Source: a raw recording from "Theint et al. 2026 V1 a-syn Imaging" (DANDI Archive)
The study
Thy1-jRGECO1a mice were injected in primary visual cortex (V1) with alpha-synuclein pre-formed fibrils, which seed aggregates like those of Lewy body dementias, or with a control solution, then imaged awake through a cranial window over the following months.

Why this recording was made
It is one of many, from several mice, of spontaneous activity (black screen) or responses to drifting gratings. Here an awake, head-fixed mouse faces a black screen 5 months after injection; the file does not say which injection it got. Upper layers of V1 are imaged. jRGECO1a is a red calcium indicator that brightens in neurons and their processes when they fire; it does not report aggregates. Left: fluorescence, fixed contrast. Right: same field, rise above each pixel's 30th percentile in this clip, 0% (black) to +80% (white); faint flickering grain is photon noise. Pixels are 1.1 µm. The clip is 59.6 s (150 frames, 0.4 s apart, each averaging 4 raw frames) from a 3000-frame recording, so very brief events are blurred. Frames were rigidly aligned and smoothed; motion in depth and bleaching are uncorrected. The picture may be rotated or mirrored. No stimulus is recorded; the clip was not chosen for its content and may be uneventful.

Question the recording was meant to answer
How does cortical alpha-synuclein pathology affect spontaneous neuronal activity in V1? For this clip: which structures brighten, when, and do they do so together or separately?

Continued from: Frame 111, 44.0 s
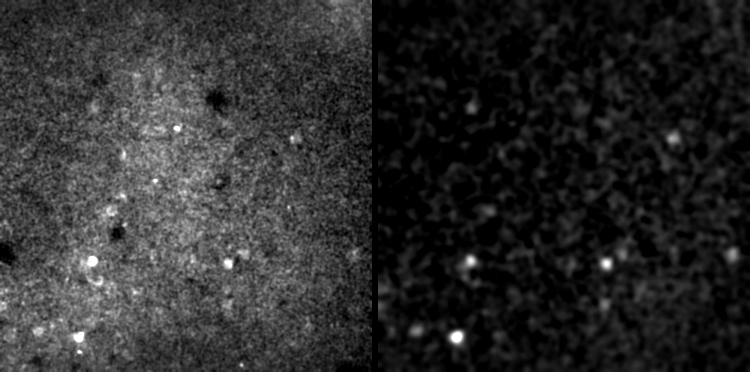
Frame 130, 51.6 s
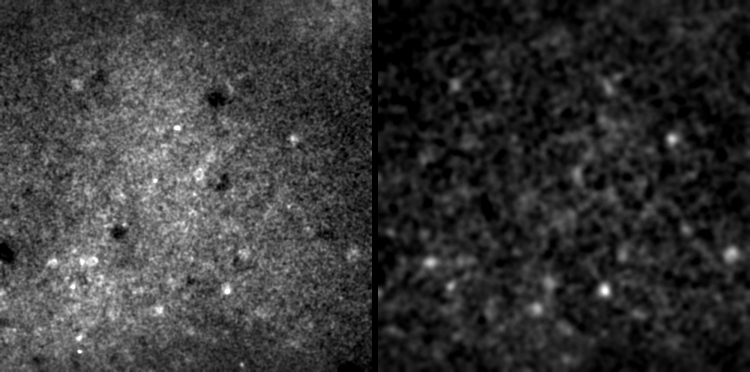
One neuron or process keeps its calcium signal while the activity around it breaks up. The right-hand lower-left neighbour stays strong through 47.2 s, weakens from 47.6 s, flares slightly at 48.4 s and is gone by about 49.6 s, roughly six seconds after it began. The deposit just below it never changes, so prolonged or repeated firing is much likelier than refocusing. Its left neighbour fires again at 44.4 s, to about 85%, and fades by 45.6 s.

Other sites act separately. A structure beside the middle vessel is bright at 46.4 s, absent at 48.0 s and back at 49.2 s with a partner above it, which fits repeated firing. The strongest single event comes below the right-hand vessels: a soma there, weakly raised before, reaches about 100% at 49.6 s with the neuropil at only 4%, halves at 50.0 s and is a trace at 50.4 s.

The tissue falls below its usual level at 50.4 s, a brief lull. Then at 51.6 s the neuropil rises moderately with scattered structures and ring-like, probably somatic, outlines. Those right of the upper vessels and at the right edge occupy their 44.0 s places, so the same cells have probably been recruited again by shared drive.

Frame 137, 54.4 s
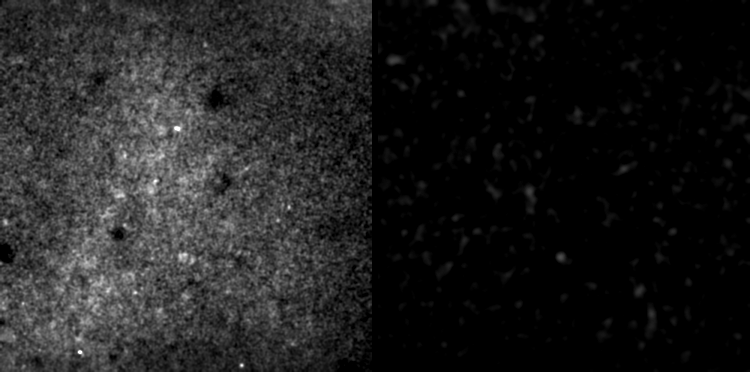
Several neurons or processes recruited around 51.6 s now finish what look like real calcium transients. The structure below the right-hand vessels is strong through 52.0 s, moderate at 52.4 s and nearly gone by 52.8 s. Those right of the upper vessels and at the right edge also dim in place, while the neuropil declines over about 1.2 s. This is slower than jRGECO1a clearance alone, so firing probably tapered off; it favours shared recruitment of these cells.

Recruitment is not simultaneous. A ring left of the middle vessel, probably a soma, is already raised at 51.6 s, peaks with others around it at 52.0 s, when the largest number of cells is active, and is back near baseline at 52.4 s. A lower-left group then replaces them.

Neuropil rises again at 53.2 s and declines through 53.6 s. At 54.0 s a ring-like, probably somatic structure lights up left of the structure below the right-hand vessels, which itself briefly returns. By 54.4 s the new ring is a weaker remnant in place, as a decaying transient would be, and the neuropil has dropped about 5% below its usual level. With the steady deposits unchanged, this is best read as a short silence after the bout.

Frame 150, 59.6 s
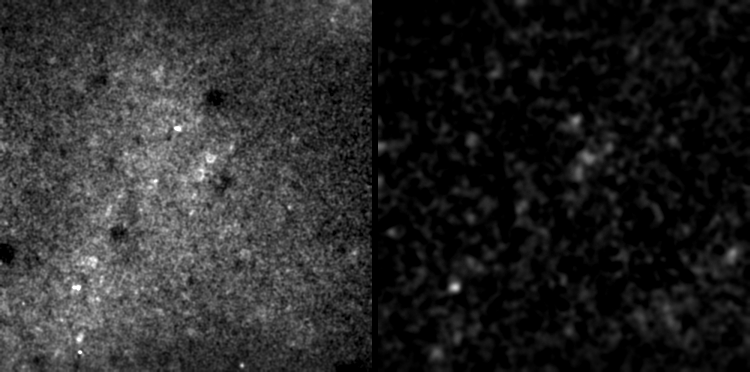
The network alternates between short silences and brief bouts in which individual neurons dominate. At 54.8 s the neuropil rises by about 9% while one soma at lower right flashes; both are gone by 55.2 s, when the tissue is below its usual level. At 56.0 s two rings left of the middle vessel, probably somata, are bright although the neuropil has only returned to baseline. Both are dimmer by 56.8 s, when one structure at lower left becomes very bright. It was faintly raised at 56.4 s, fades to about three quarters at 57.2 s and is nearly gone at 57.6 s, a well-resolved transient in a cell.

The shared rise comes at 57.2 s, strongest in the upper left tissue at about 14%. The upper of the two rings flares with it, and a soma below the right-hand vessels peaks at about 60% at 57.6 s. The neuropil is below its usual level again by 58.8 s. At 59.6 s both rings return in the same places, the upper now no weaker than the lower, while another structure above them builds from a weak start at 58.8 s. A different lower-left neighbour also brightens.

These unequal courses suggest cells recruited separately within loosely shared activity, and the steady deposits argue against depth drift as their main cause. Nothing here reveals whether synuclein pathology shapes this pattern.

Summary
In upper V1, spikes admit calcium into excitatory neurons and their processes. jRGECO1a brightens as it binds calcium; in Thy1-jRGECO1a V1 cells the signal halves in roughly 0.1 to 0.2 s (PMC6181368), so it can vanish within one frame here. Rings 10 to 13 µm across show that the plane holds many somata, probably in layer 2/3. Without a visual stimulus, recurrent circuits, long-range inputs and arousal probably set this activity. The tissue alternated between near silence (0.0, 19.6, 41.2-41.6 s) and brief shared neuropil rises of mostly 5 to 18%, the largest 33% at 22.0 s, with changing subsets of somata standing out.

The quick collapses, as at 6.4 and 20.8 s, fit calcium clearance. Small steady deposits and vessel gaps did not change with the neuropil, so brain movement in depth probably contributed little, apart from a possible small shift at 20.0 s. In another recording of the same field, neuropil brightened every 4 s, the period of the gratings, by similar amounts, and often fell as fast. Individual cells gave clear transients: below the right-hand vessels at 28.0-29.6 s and again at 49.6-50.4 s, and a ring active with dips at 34.8-39.6 s. The lower-left structure above a constant deposit varied on its own, so I now favour real activity there.

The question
The movie answers what brightens and when, but not how synuclein pathology affects activity. Neuropil brightens nearly together across the field, as known for layer 2/3 of V1 (PMC5519560). More cells are active when it is high, yet once the shared signal is removed, cells show almost no correlation with one another and most local events last one frame. Examples of separateness are the ring at 36.4-36.8 s, active while neuropil was near baseline, the soma that fired at 10.0 s between shared rises, and the lower-left neighbours diverging at 44.0 s. The exact degree of synchrony is limited by 0.4 s sampling and photon noise. The injection is unknown, aggregates are unlabelled and one minute from one animal gives no comparison. Other work found raised spontaneous activity in somatosensory cortex nine months after striatal fibril injection (PMC8643497), but neither normal nor altered activity can be inferred here.

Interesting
1. The soma between the two right-hand vessels fired at least seven times (about 4, 15.6, 22.8, 26.4, 29, 34 and 57.2 s), sometimes while shared activity was fading. It could be a cell loosely coupled to the population. Moderate confidence; follow it over the full recording and relate its spikes to the neuropil.

2. The lull at 39.2-42.8 s, the longest in the clip, gave way to stepwise recruitment and a shared rise at 43.2 s. This could be an arousal or cortical-state transition. Low to moderate confidence; record pupil, running and local field potential.

3. A few compact points, such as the one left of the upper vessel, stay bright in every frame, through quiet and active periods. Lysosomal indicator is the likeliest source, since jRGECO1a puncta carry LAMP1 and respond weakly (PMC4846379); lipofuscin is possible. Fairly confident that they are not transient firing, less sure of their identity; test emission spectra, then stain the same tissue for LAMP1 and phosphorylated synuclein.

